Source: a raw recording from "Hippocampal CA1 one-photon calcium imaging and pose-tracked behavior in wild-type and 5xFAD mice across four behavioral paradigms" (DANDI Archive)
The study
The authors imaged dorsal hippocampal CA1 in freely moving wild-type and 5xFAD mice across open-field and contextual fear tasks, to ask how cells represent place, movement, objects and context.

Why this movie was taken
It is one of many sessions. A 7-month-old wild-type male explores a 44 x 44 cm arena with four fixed objects, day 3 of 4; no drug is mentioned. A head-mounted one-photon miniscope views CA1 through a GRIN lens; virally expressed GCaMP6s brightens as calcium rises in active neurons. Left: fluorescence, fixed contrast. Right: local dF/F above each pixel's 30th percentile, diffuse background removed, black 0 to white +31.7%; field-wide changes show only on the left. The 59.52 s clip starts 333 s into the session; each of 169 frames averages 7 (about 0.35 s), blurring fast events. Pixel 2.12 µm. Motion-corrected by the authors; lossy compression leaves blocky texture. The animal is not shown. Scored: object 3 at 0.0-0.5, 31.8-32.4, 40.7-43.3 s; object 4 at 29.2-30.4 s; rearing 4.3-6.0, 12.8-13.7, 55.8-56.7 s; centre 18.9-20.2, 31.5-35.7 s; fastest 18-20 s (mean 20 cm/s), mostly 0-3 cm/s after 38 s.

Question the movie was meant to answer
Which CA1 cells are active, when, and does their activity relate to place, movement, rearing or objects?

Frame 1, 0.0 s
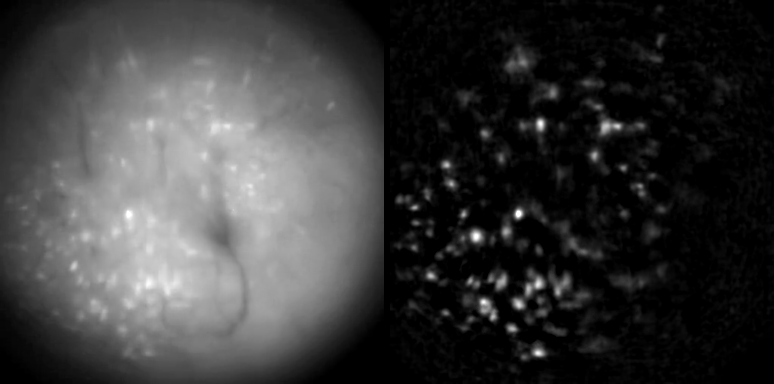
The film looks down on the CA1 pyramidal layer of a wild-type mouse, where densely packed pyramidal cells integrate input from CA3 and entorhinal cortex. In other work, many of these neurons are place cells, firing in bursts when the animal crosses one part of the arena, so only a small fraction is active at any moment; some cells also vary with speed, objects or behaviour. Spiking opens voltage-gated calcium channels, and GCaMP6s brightens as it binds the calcium that enters. It decays over a second or more, so each frame reports recent firing, not single spikes. The experiment asks which cells fire as the mouse runs, rears and visits objects.

Now, with the mouse scored at object 3, a few dozen compact, soma-sized spots stand above their own low level, several strongly, while most of the field is silent. They cluster on one side of the looping blood vessel, which shows dark because blood absorbs light. The nearly empty far side may hold cells that are silent, unlabelled or out of focus. Fainter, hazy patches are probably deeper cells or neuropil. One frame cannot link any cell to the object: position, movement before the clip or spontaneous bursting could explain these signals equally well.

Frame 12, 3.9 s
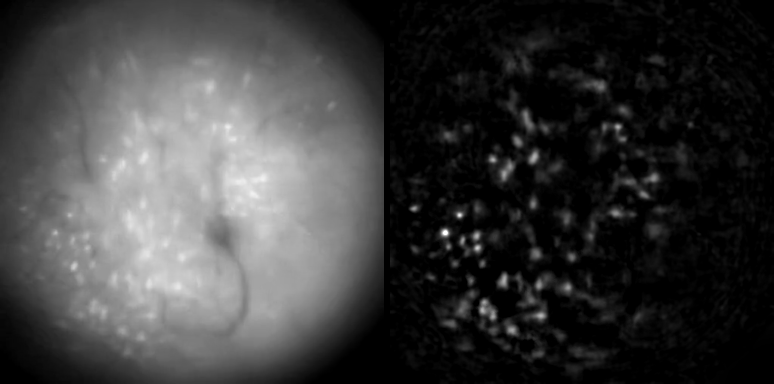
CA1 hands activity from one set of cells to another within four seconds, as expected where pyramidal cells fire in brief bursts. The brightest cell at the start dims gradually, to about half by 2.5 s. In the densely labelled region, three neighbours join one after another and are bright together by 2.1 s, and a strong cell with a hazy surround appears at 1.4 s. That cell dims over the next two seconds, as GCaMP6s would after a burst ends, while a few others persist, probably through repeated firing. By 3.9 s a different group has come on nearer the field centre, with small sharp spots toward the edge.

Raw fluorescence steps up about 5% across the whole field at 3.2 s, even over the sparse far side, and then climbs further beside the vessel's straight part. The local part is probably pooled neuropil and out-of-focus cells; the field-wide part may be partly optical, because the vessel's straight part also blurs at 3.2 s. The new group precedes scored rearing (4.3 s): approach, changing position or spontaneous firing could recruit it. Object 3 ended at 0.5 s, yet many cells stayed active, so they do not simply track the visit.

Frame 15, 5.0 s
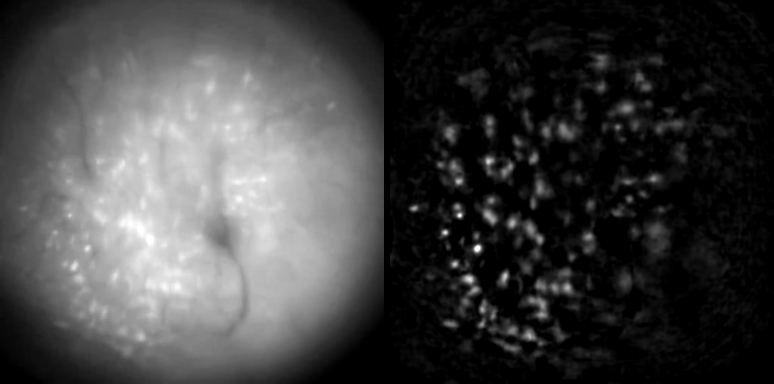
CA1 recruits a broader set of cells as scored rearing begins (4.3 s), while individual neurons take turns. In the group of small, sharp cells near the edge, the brightest cell at 3.9 s is joined by a neighbour at 4.3 s. A third flares at 4.6 s and is brightest by 5.0 s as the first fades, as separate, staggered bursts would look. A cell inside the vessel loop peaks at 4.3 s, then dims as neighbours rise beside it.

From 4.6 s, many softer spots emerge across the central field. Raw fluorescence rises throughout, by about 8% from 3.9 to 5.0 s, almost equally over the sparse far side; beside the vessel's straight part it has levelled off by 4.6 s. So even a rise fits diffuse neuropil and scattered light, or head movement changing how light is collected, better than activity moving between regions. It also began a second before the scored rear, so the rear itself cannot have started it. The loop keeps its contrast but the vessel's straight part stays blurred, so a slight tilt may have revealed or hidden cells. Rearing, position or raised arousal could each drive the real part; one rear cannot separate them.

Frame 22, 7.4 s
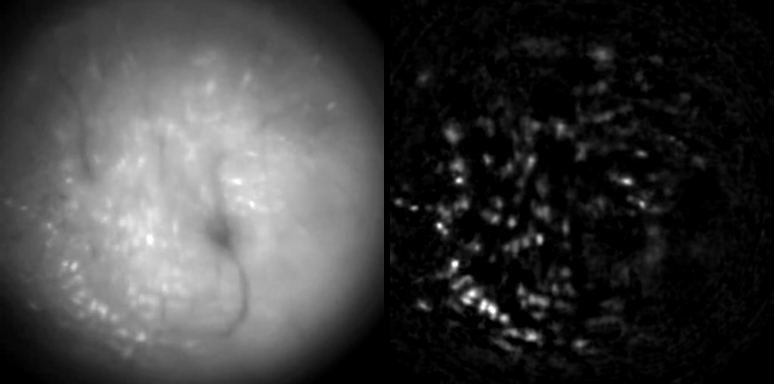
CA1 reaches a broad peak of activity during the rear, then falls back to a smaller set of cells as it ends (scored at 6.0 s). Many separate cells and raw fluorescence rise together to 5.3-5.7 s, when the whole field is about 17% brighter than before the rise; by 6.4 s the central field has dimmed. The sharp cell that led at 5.0 s fades over about a second, as GCaMP6s would once firing slows.

Other neurons run on a different schedule. A cluster near the lower edge of the labelled region switches on strongly by 5.7 s and stays bright to 7.4 s, outlasting the rear, so its cells probably keep firing. Two compact cells beside the vessel's straight part strengthen by 5.7-6.4 s and also persist, and another small edge cell appears only at 7.1 s.

This staggering argues against one shared signal for the separate cells. However, the vessel's straight part is blurred through 6.4 s and clearer by 7.4 s, so returning focus may contribute to the central fading and the crisp edge cells. Rearing, arousal or a changed position remain possible drivers.

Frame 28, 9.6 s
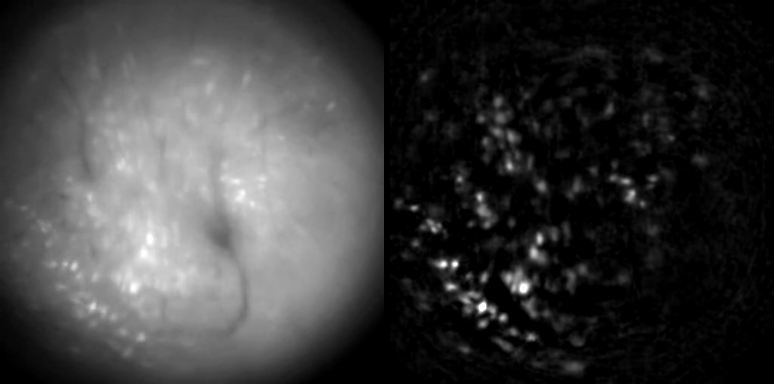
CA1 passes activity to a new set of cells within about a second, with no scored rearing or object visit. The lower-edge cluster that outlasted the rear fades gradually from 7.8 s, as expected when firing slows and GCaMP6s unbinds calcium. One of its cells stays bright to 9.6 s, so the neighbours do not stop together.

From 8.5 s, cells between that cluster and the vessel loop brighten in steps, one becoming very strong by 9.6 s as raw fluorescence also rises around them. The dark gap beside them probably reflects background removal, not inhibition. At 8.9 s, a silent cell joins its already active edge neighbour, and by 9.6 s more cells come on beside the vessel's straight part and in the upper central field.

The vessel stays similarly sharp, so focus drift explains this turnover less well than it did during the rear. The mouse is moving along the wall, at a mean of 11 and then 6 cm/s, so entry into new place fields is a natural explanation; changing speed or spontaneous bursts remain possible.

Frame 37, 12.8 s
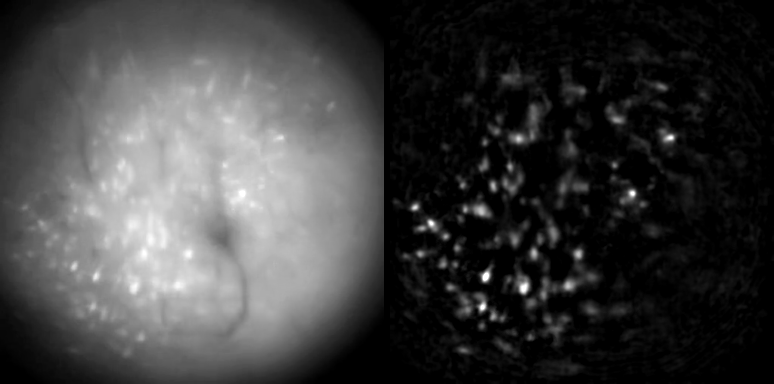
CA1 keeps rotating its active set, with neurons clearly differing in how long they stay active. A cluster of cells high in the labelled region flares within about 0.35 s at 9.9 s, holds to 10.6 s, then fades, with two of its brightest cells near half by about 12 s, as expected for a brief shared burst followed by GCaMP6s decay. The paired edge cells from 8.9 s also fade, while a neighbour strengthens by 11.3 s and stays bright. The very strong cell near the vessel loop persists throughout, probably by firing repeatedly.

Beyond the vessel's straight part, a compact cell switches on at 9.9 s and remains active to 12.8 s, confirming that this sparse side holds functional labelled cells. Its neighbours nearer the vessel dim until one dominates.

At 12.8 s, as the second scored rear begins, broad, soft patches spread through the central and upper field and raw fluorescence rises. This resembles the first rear, so rearing or arousal may recruit CA1 broadly. However, the raw rise is nearly equal over the sparse side and starts by 12.4 s. At 12.0 s the whole field had dropped about 5% in one frame, faster than single cells here fade, so head movement probably alters the light as well.

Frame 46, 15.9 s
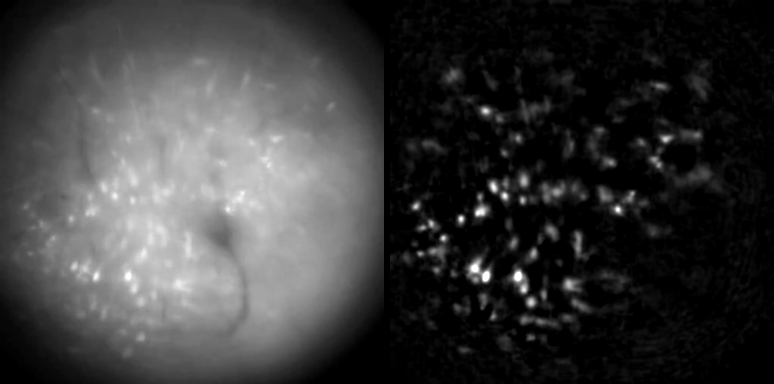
CA1 repeats the first rear's pattern: activity rises broadly during the second scored rear, then a different set of cells takes over. Raw fluorescence peaks at 13.5 s and has eased by 14.2 s, just after the rear ends (13.7 s). Two rears with a similar surge strengthen a link to rearing or arousal, though head movement accompanies both. The raw surge covers the whole field, including the sparse side, and drops about 5% in one frame at 14.2 s, faster than single cells here fade, so part of it is probably optical. The separate cells are better evidence: many stay bright past 15 s, after that glow has gone.

A central cell flares at 13.8 s and fades over the next two seconds, as a brief burst would. Nearby, a silent cell joins its strong neighbour from 13.1 s, and both then stay bright, probably by firing repeatedly. Hazy signal inside the vessel loop lingers to 14.9 s, more like neuropil or out-of-focus cells than single somata.

From 14.2 s, a cell toward the edge brightens and a neighbour joins it. By 15.6-15.9 s, a band of mid-field cells, a lower cell group and cells beyond the vessel's straight part are active too. The vessel stays similarly sharp, so this late recruitment is less likely to be a focal effect.

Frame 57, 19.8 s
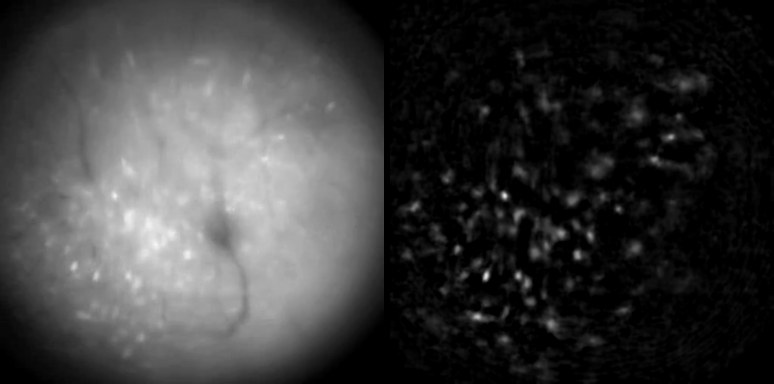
CA1 shifts from many sharply active cells to weaker compact signals as the mouse reaches its fastest running (18-20 s) and crosses the centre. First the active set turns over. One of the paired lower cells fades while its partner persists, and between them and the vessel a cell that had been moderately active since 9.6 s surges to become one of the brightest by 17.4 s. It dims over the next two seconds, consistent with a burst and GCaMP6s decay. This burst precedes the scored centre visit, so a place field is possible, but one pass cannot establish it. On the sparse side, the compact cell that was active at 9.9-12.8 s strengthens again at 16.7-17.7 s, then fades, so it fired a second bout.

From 18.8 s compact signals weaken together, while raw fluorescence rises about 5% across the field. The strongest cells fall from about 21% above their own low level at 18 s to 11% at 19.8 s, too large a fall for that glow to hide, so their calcium really dropped. At 20 cm/s the mouse probably crosses any one place field in about a second, leaving each cell little time to build up calcium. The field-wide rise may be neuropil and deeper cells, or head movement. The vessel loop keeps its contrast, so defocus is a weaker explanation. The mid-field band from 15.9 s had already faded by 17.4 s.

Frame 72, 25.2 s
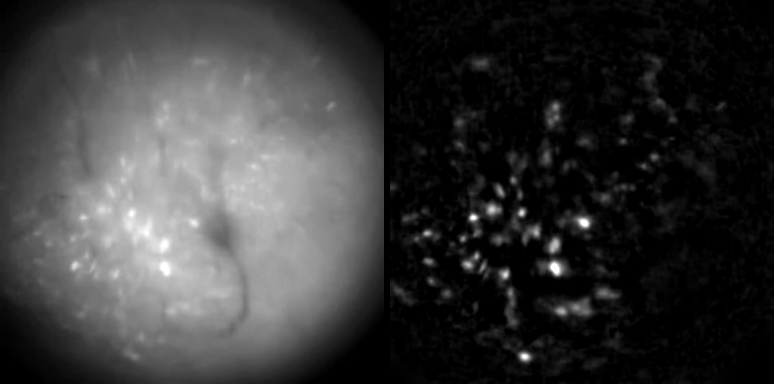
CA1 returns from the weak signals of the fast run to strong, separate cell signals once the mouse has left the centre (20.2 s). Compact signals are still weak at 20.5 s, but by 21.6 s a central cell, a lower one and a close pair beyond the vessel's straight part stand out, while broad raw fluorescence begins to fall. These are mostly new cells; those bright before the run keep fading, so the glow was not simply hiding them. Slower movement may let cells fire for longer within each place field.

The neurons then follow separate schedules. The sparse-side pair fades by 23.4 s and the lower cell by 25.2 s, as after short bursts. The central cell declines slowly, while the neighbour just below, faint at 22.7 s, is strong by 23.4 s and stays bright, probably through repeated firing. By 25.2 s, a cell beside the vessel's dark upper end flares, and hazier signal grows inside the loop. The loop stays at least as clear as during the run, though a small focus shift could still help separate cells emerge. Successive place fields could produce this sequence, but no object visit or rear is scored, and position is not shown.

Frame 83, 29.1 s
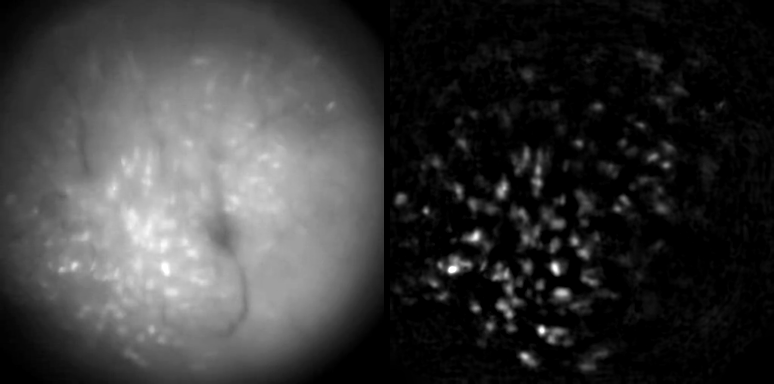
CA1 first keeps a small set of cells firing on separate schedules, then recruits a much broader population just before the scored visit to object 4 (29.2 s). The cell beside the vessel's dark upper end fades from 26.2 s and is down to about half by 27.6 s, as GCaMP6s would after a burst. The strong cell above the loop's hollow stays bright for nearly four seconds more, which implies repeated firing. Meanwhile a strand of neighbouring cells, its first member already bright at 25.2 s, fills in stepwise to 28.3 s, and a mid-field group appears by 26.6 s and persists.

Between 28.3 and 29.1 s, many somata rise on both sides of the vessel, including strong cells toward the edge and a compact cell inside the loop, while the strand weakens. Raw fluorescence rises too, though only by about 2%. Starting before scored contact, this fits approach, a new position or arousal better than touching the object. The vessel remains similarly sharp, so focus alone is a less likely cause, though a small tilt could still reveal some cells.

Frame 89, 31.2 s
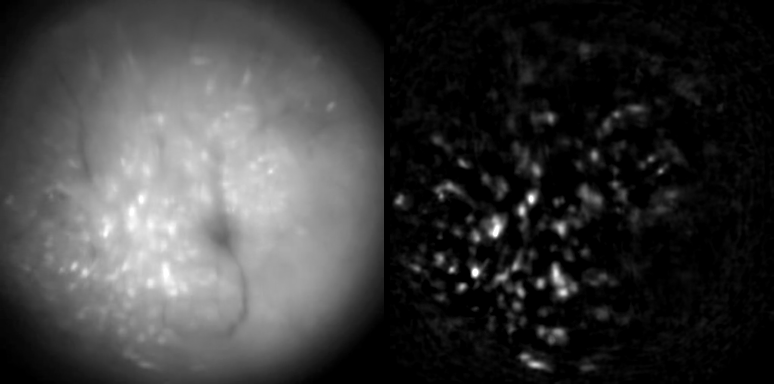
CA1 replaces much of the set active around object 4 (scored 29.2-30.4 s) as the mouse finishes the visit, while the population as a whole stays busy. The strong cell toward the edge, already bright before contact, dims steadily to 30.5 s, as GCaMP6s would once firing slows. A cell above the vessel loop's hollow peaks at 29.4-29.8 s, during contact, then weakens as its upper neighbour strengthens.

From 30.1 s, new cells take over: one beside the fading edge cell is strong by 30.5 s, a mid-field cell brightens and is joined by its neighbour at 30.8 s, and a large nearby signal flares at the same time. These late cells outlast or follow contact and precede centre entry (31.5 s), so departure, running or a new place field fits them better than touch.

Oblique streaks and a curved upper band also appear from 30.1 s. They are not soma-shaped, and probably reflect neuropil, overlapping cells or a small tissue shift, so part of this turnover may be optical.

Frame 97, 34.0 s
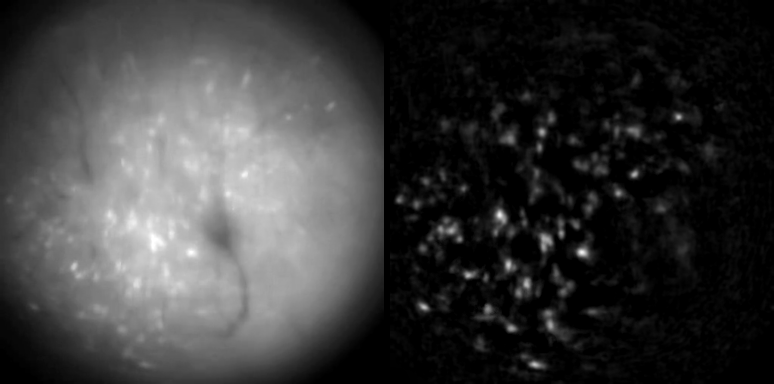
CA1 lets the set active after object 4 run down as the mouse enters the centre (31.5 s) and visits object 3 (31.8-32.4 s), then brings up a largely different set. The aligned mid-field cells, the large signal beside them and the strong edge cell all dim from 31.5 to 32.9 s, as expected when firing slows and GCaMP6s unbinds calcium. Few cells rise against this trend; one upper-central cell strengthens around the visit, peaks near 32.6 s and then weakens.

Between 32.9 and 33.7 s, within the same centre visit, a cell beside the vessel's dark widening and several mid-field cells switch on, as do compact cells beyond the vessel's straight part. Most stay bright at 34.0 s, too late for touch to be the simplest trigger. Leaving the object or entering new place fields fits better.

The oblique streaks also fade and one thin limb of the vessel loop becomes less distinct, while the rest of the vessel keeps its contrast, so a slight local tilt may exaggerate the switch.

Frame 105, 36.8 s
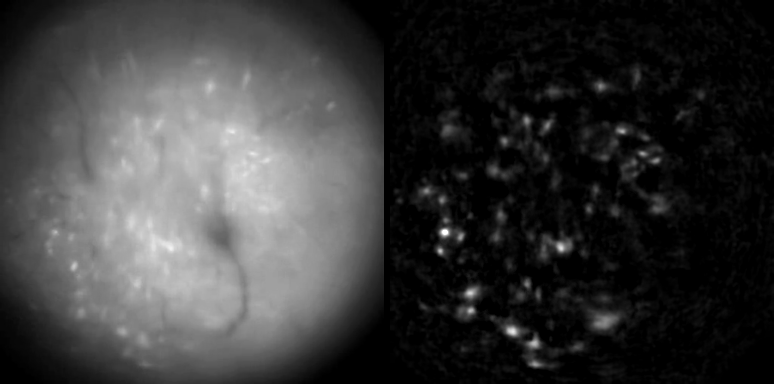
CA1 lets most of the centre-visit set run down and recruits a smaller set, mainly toward the edges of the labelled region, as the mouse leaves the centre (35.7 s). The cell beside the vessel's dark widening fades from 34.4 s and is nearly gone by 36.5 s, while other mid-field cells dim more slowly and raw fluorescence there falls, as expected when firing slows. One cell between them rises by 35.1 s and stays bright to 36.8 s, probably by firing repeatedly.

A lower cell flares at 35.8 s, weakening by 36.8 s as a neighbour appears below it; a compact edge cell is very strong by 36.5 s. This timing fits new place fields outside the centre, but one exit cannot test that. Beyond the vessel's straight part, a close pair brightens at 35.1-35.4 s, then small neighbours take over. Broad haze inside the loop is probably neuropil or out-of-focus cells. The loop stays visible, so large defocus is unlikely, though slight tilt could contribute.

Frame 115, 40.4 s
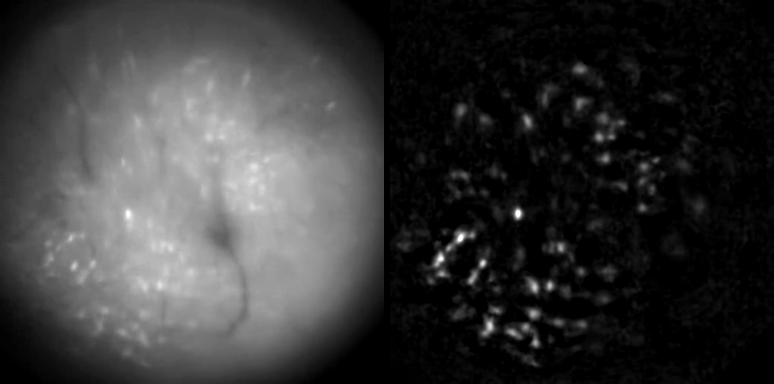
CA1 settles into a more stable active set as the mouse slows (mostly 0-3 cm/s after 38 s). The very strong edge cell from 36.5 s fades by 37.6 s, while its faint neighbour becomes the brightest. By 37.9 s a short chain of adjoining cells has joined that neighbour, and it stays bright to 40.4 s, too long for one burst's GCaMP6s decay, so its cells probably keep firing. The mouse stays in a corner throughout, so remaining in one place field would fit, but so would repeated bursts at rest, such as those accompanying sharp-wave ripples in other work. Part of the set is familiar: about seven of 36 sites lit at 2.5-3.6 s, soon after the first object 3 visit, are lit again at 37-39 s, which hints at a revisited place.

Turnover continues elsewhere. The lower pair bright at 37.6 s fades, as does the haze inside the loop. An isolated mid-field cell appears at about 38 s, holds, then steps up again at 39.7 s to near its peak, suggesting at least two bursts. Its rise precedes object 3 contact (40.7 s), so touch cannot have started it; approach or position could.

By 40.4 s, soft upper patches and lower streaks appear, perhaps partly from tissue shift.

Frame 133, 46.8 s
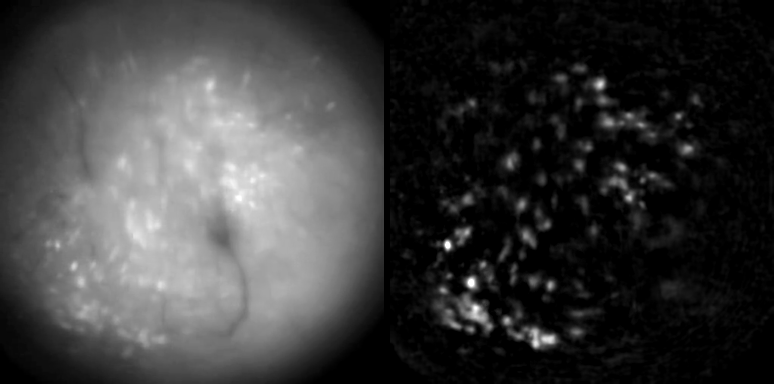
CA1 recruits many cells as the mouse investigates object 3 (40.7-43.3 s), quiets after it leaves, then becomes broadly active again. The rise starts within half a second of contact and peaks near 42 s, when the area of bright cells has nearly doubled. By 41.5 s a cell high in the labelled region and a lower-edge cluster are strong, while a cell near the vessel's dark upper end flares and weakens by 42.5 s. The high cell stays bright to 45.7 s, then dims, so its response may relate to the object or the place beside it; one visit cannot separate these. The vessel's straight part is less distinct near 42 s, so a slight tilt may add to this recruitment.

The isolated mid-field cell fades during contact, so it fits approach better than touch. The edge chain narrows to one dominant cell, while a nearby group gains strength from 43.6 s.

At 46.8 s, soft mid-field spots, a lower-edge patch and raw fluorescence rise with no scored rear or object visit. Rearing is therefore not required for broad recruitment. The mouse has left the corner for the wall at 45.5 s, so a small change of place or unscored movement could cause this, as could a synchronous burst at rest, perhaps with a ripple; slight tilt remains possible.

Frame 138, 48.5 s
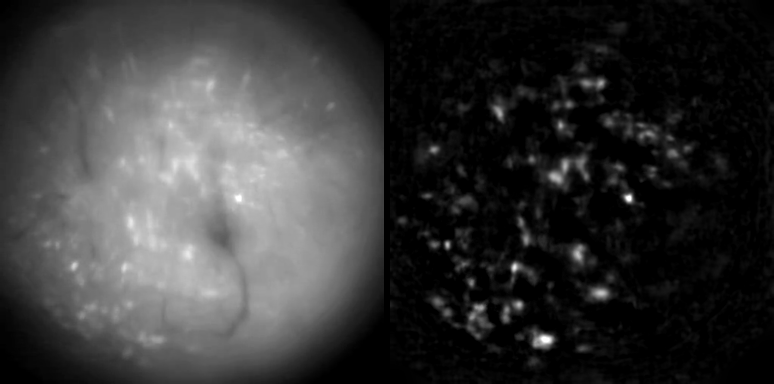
CA1 does not simply fall quiet after the broad recruitment at 46.8 s; as the total declines and raw fluorescence drops about 6%, it hands activity on over about 1.5 seconds, with no scored rear or object visit. The two strongest compact cells near the edge dim steadily and the neighbouring lower-edge cluster weakens, as expected when firing slows and GCaMP6s unbinds calcium. The lower-edge patch stays bright, probably through repeated firing.

Other cells rise in steps. One beside the vessel's dark widening strengthens by 47.1 s and stays bright while its neighbours fade. A cell high in the labelled region and another inside the loop come on by 47.5 s, a second loop cell follows from 47.8 s, and a mid-field group builds from 48.2 s.

Ripples last under a tenth of a second in awake mice (PMC5263253), so this staggering makes one ripple burst an unlikely cause; successive ripples, small movements or place-field changes fit better. The vessel's straight part stays clear and only a thin inner limb of the loop fades, so tilt is probably a minor factor.

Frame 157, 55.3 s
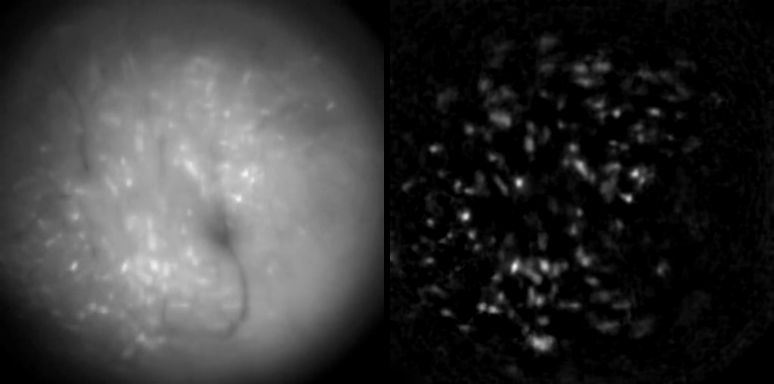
CA1 lets the earlier set run down, passes through brief single-cell bursts, then builds a modestly larger active population before the third scored rear (55.8 s). The mid-field group and the cells inside the loop weaken by 50.7 s. Meanwhile an edge cell, already bright at 49.6 s, peaks near 50.7 s and fades over the next two seconds, as expected for a short burst followed by GCaMP6s decay. A lower cell flares and fades on a similar schedule. The compact cell near the vessel's dark widening, bright since 47.1 s, dims, then is strong again from 51.4 to 54.2 s, so it must have fired again.

From about 51.7 s raw fluorescence rises a few percent across the field, most around that cell. The area of bright cells peaks near 53.5 s, at only about 60% of its size in the first rear, and has eased slightly by 55.3 s, though a cluster above the loop and scattered somata are still joining at 54.2-55.3 s. Because this starts over two seconds before the rear, rearing itself cannot have triggered it; approach, arousal or a new position could, with the mouse near the wall and almost still (about 1 cm/s). Soft upper patches and the sharper loop at 55.3 s suggest that a focus shift contributes late.

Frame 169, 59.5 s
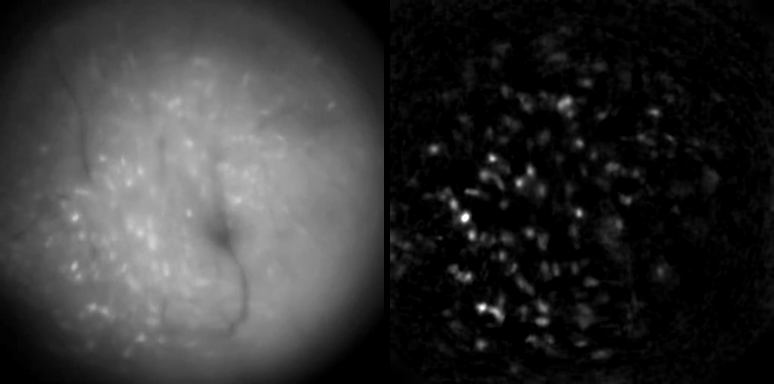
CA1 is already past its peak as the third scored rear begins (55.8 s), and hands activity to cells nearer the edge. The cluster above the loop and the cells around the vessel's straight part weaken from 56.0 s, with raw fluorescence falling across the field to the lowest level of the clip by about 58 s. Unlike the first two rears, this one brings no fresh surge, so broad recruitment may reflect arousal or the lead-up to a rear more than rearing itself.

Individual cells again keep separate schedules. A lower cell strengthens by 56.7 s and stays bright to the end, probably through repeated firing. An edge group peaks near 57.4 s, and a cell beside the dark widening peaks at 58.1-58.8 s. One edge cell fades during the rear, then flares at the same spot from 59.1 s, which implies a new burst. A revisited place field or repeated bursts at rest could explain that.

The vessel loop keeps its contrast, so tilt is unlikely to explain the whole shift. Linking these cells to place or behaviour needs position tracking and repeated visits.

